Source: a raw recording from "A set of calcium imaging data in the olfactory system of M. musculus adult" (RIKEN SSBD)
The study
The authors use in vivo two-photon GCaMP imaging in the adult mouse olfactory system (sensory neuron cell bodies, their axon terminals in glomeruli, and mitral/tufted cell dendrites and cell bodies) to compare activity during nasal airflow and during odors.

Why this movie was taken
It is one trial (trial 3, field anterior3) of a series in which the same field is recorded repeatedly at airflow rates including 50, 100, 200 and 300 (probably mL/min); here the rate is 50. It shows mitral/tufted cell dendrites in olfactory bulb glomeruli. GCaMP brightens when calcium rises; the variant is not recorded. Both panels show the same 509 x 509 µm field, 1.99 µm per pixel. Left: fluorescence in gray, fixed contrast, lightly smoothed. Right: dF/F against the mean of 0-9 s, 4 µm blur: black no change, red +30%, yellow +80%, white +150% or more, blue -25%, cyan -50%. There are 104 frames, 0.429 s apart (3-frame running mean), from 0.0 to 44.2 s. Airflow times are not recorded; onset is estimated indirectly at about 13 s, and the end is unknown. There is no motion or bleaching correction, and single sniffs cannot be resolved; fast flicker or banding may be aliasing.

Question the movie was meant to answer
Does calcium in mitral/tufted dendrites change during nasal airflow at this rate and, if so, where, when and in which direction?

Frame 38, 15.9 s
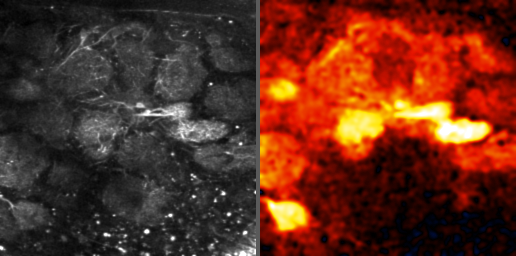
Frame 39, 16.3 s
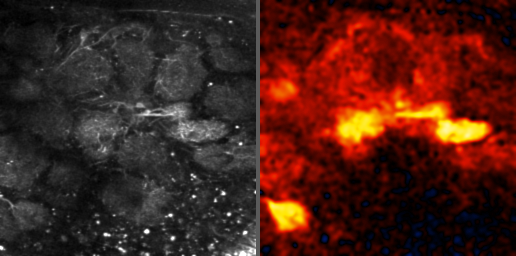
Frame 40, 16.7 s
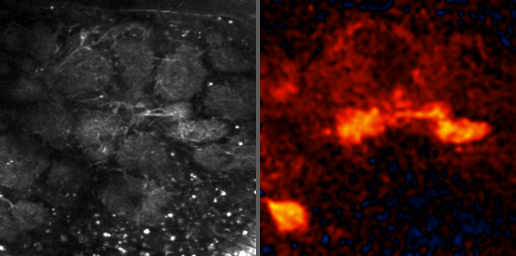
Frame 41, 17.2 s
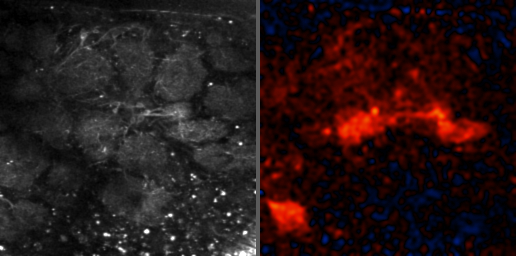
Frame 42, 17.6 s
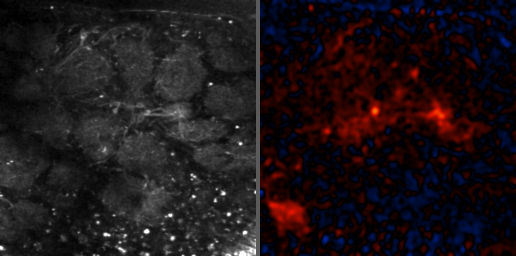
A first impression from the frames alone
Glomeruli with similar peaks end their airflow response at different times. At 15.9 s the large edge glomerulus has fallen to about 42% from about 145%, while the central one holds about 97% from a similar peak. The two small edge glomeruli part at 16.3 s, and the strongest pair's members part at 17.2 s despite a shared onset. The notes find the edge/central contrast again in repeat trials. With one indicator, duration looks like a glomerulus-specific property separate from amplitude. Receptor adaptation, periglomerular inhibition or local calcium clearance could set it.

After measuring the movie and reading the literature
Some glomeruli outlast equally bright neighbours in airflow
When air starts flowing through a mouse's nose, glomeruli of the olfactory bulb switch on almost together but some stay active about half a second longer than others, repeatably across trials in this one field.

What could not be tested comes first: no sensory terminals, drugs, flow record or second animal are available, so any cause is inference. Of the three contrasts named, one stands firmly.

A glomerulus joins sensory neurons of one receptor to the dendrites of a few output cells. At rate 50 nearly the whole field lights up at about 13-14 s. The large edge glomerulus has then fallen to 30% of its peak at 15.9 s while the central one holds 58%, with half-rises 0.04 s apart. Central outlasts edge in 4 of 4 rate-50 trials, and in the rate-100 and rate-200 movies, though the rate-100 gap is within sampling jitter. Their peaks are close in three trials and less so in the fourth, where the gap is smallest.

The small edge glomeruli also part in 4 of 4 trials, but their peaks are not similar and the lower starts later. The strongest pair cannot be judged: 38% of one member's pixels are clipped, and those pixels match its partner at 15.9 s.

How general is it? Of eight ROI pairs with peaks matched within 25%, seven keep their order in every trial, but only three differ by more than 0.15 s each time, and one of these is the clipped pair. Over twelve ROIs timing is repeatable (ICC 0.94). Yet brighter ROIs last longer (rho 0.69-0.83), so duration is only partly separate from amplitude; the remainder repeats between trials.

Running mean, gamma, drift and halo light do not produce the edge/central difference.

Could slow calcium removal do it? In the two movies where signals stay raised until about 23.5 s and fall together, central falls at least as fast as edge, so clearance is unlikely for that pair. For the small edge pair the test goes the other way: the longer one keeps more late signal, and its decay shortened from 1.53 to 0.83 s over trials. Clearance stays open there.

If the common fall marks flow end, the rate-50 responses end during flow, by adaptation or inhibition. At high flow, edge and central reach equal plateaus, so early decay is not the same property as sustained level.

The nearest paper opened, PMC8059884, shows glomerulus-specific durations and adaptation at these dendrites for odors. PMC8578712 finds glutamate timing largely unchanged by GABA_B block, but adaptation partly reduced by glutamate block; neither tests airflow. What is left as new is a repeatable offset difference during airflow, in one field, probably one mouse. The likely source paper could not be read.

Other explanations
Contributors may combine, so these do not sum to 1.
1. Clearance or indicator level: about 8% for edge/central; open (about 35%) for the small edge pair, whose late tail is also slow at flow-off.
2. Amplitude or indicator nonlinearity: likely partial contributor (R2 0.35-0.49); about 10% as the whole cause for edge/central, since dF is only 8-14% larger in central in trials 1-3 and its dF/F is smaller.
3. Periglomerular or lateral inhibition ending some responses early: about 25%, untested. A small undershoot in the lower central ROI (-0.02 to -0.06 of peak at 18-23 s, 4 of 4 trials) permits it.
4. Different mitral/tufted mixture or depth: about 20%. PMC6597857: mitral median 1309 ms, superficial tufted 788 ms.
5. Trace odor in the air line: about 15%; not excludable.
6. Processing: clipping is disqualifying for A/B only; not for edge/central.

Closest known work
NEAREST OPENED: PMC8059884 (passages read). Same: glomeruli driven together differ in response duration and adaptation at MT dendrites. Differs: odor, glutamate as main readout. Left as new: repeatable offset differences during nominally odorless airflow, in one field.
PMC6597857 (passages read): per-inhalation durations diverse in MT cells; clean-air responses rare.
PMC8578712 (passages read): GABA_B and ionotropic glutamate block leave inhalation-linked glutamate timing largely unchanged, but the latter reduced adaptation across inhalations, so a circuit part remains possible.
PMC13116878 (passages read): airflow drive differs in amplitude between glomeruli.
PMC3027679 (passages read): flow rate changes rat MT odor responses; no glomerular map.
PMC3240484 (not opened; search abstract): receptor-neuron bursts have odor- and glomerulus-specific durations.
PMC6397951 (not opened; search abstract): glomerulus-specific onset latencies.

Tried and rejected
Could processing make it? The 3-frame running mean broadens all ROIs alike; in simulation, sampling phase alone shifts FWHM by 0.07-0.15 s, below the edge/central gap in 4 of 4 rate-50 trials (0.29-0.44 s) but comparable to the 100_4 gap (0.14 s). Edge and central lie about 0.05 s apart in scan time. Display gamma: exponents 1.0, 1.25, 1.5 all keep the order (edge 1.97/1.89/1.81, central 2.44/2.33/2.22 s). Drift at most 0.4 px within any movie. Halo subtraction: 0.05 s or less in the main movie; quadrants do not overlap for edge vs central in 2 of 3 movies tested by clear margin (50_3, 50_1: 1.83-1.92 vs 2.05-2.49) and in 50_4 by 0.05 s (1.96-2.07 vs 2.12-2.41). Clipping: undermines A/B. Selection: the first reader chose the most visible pairs, so I counted all matched pairs (7 of 8 ordered, 3 of 8 large). Airflow-off remaining signal vs rate-50 quarter-fall, 11 ROIs: no significant correlation (rho -0.15, 0.16), weak at this n. A deconvolution with truncated output is not used.

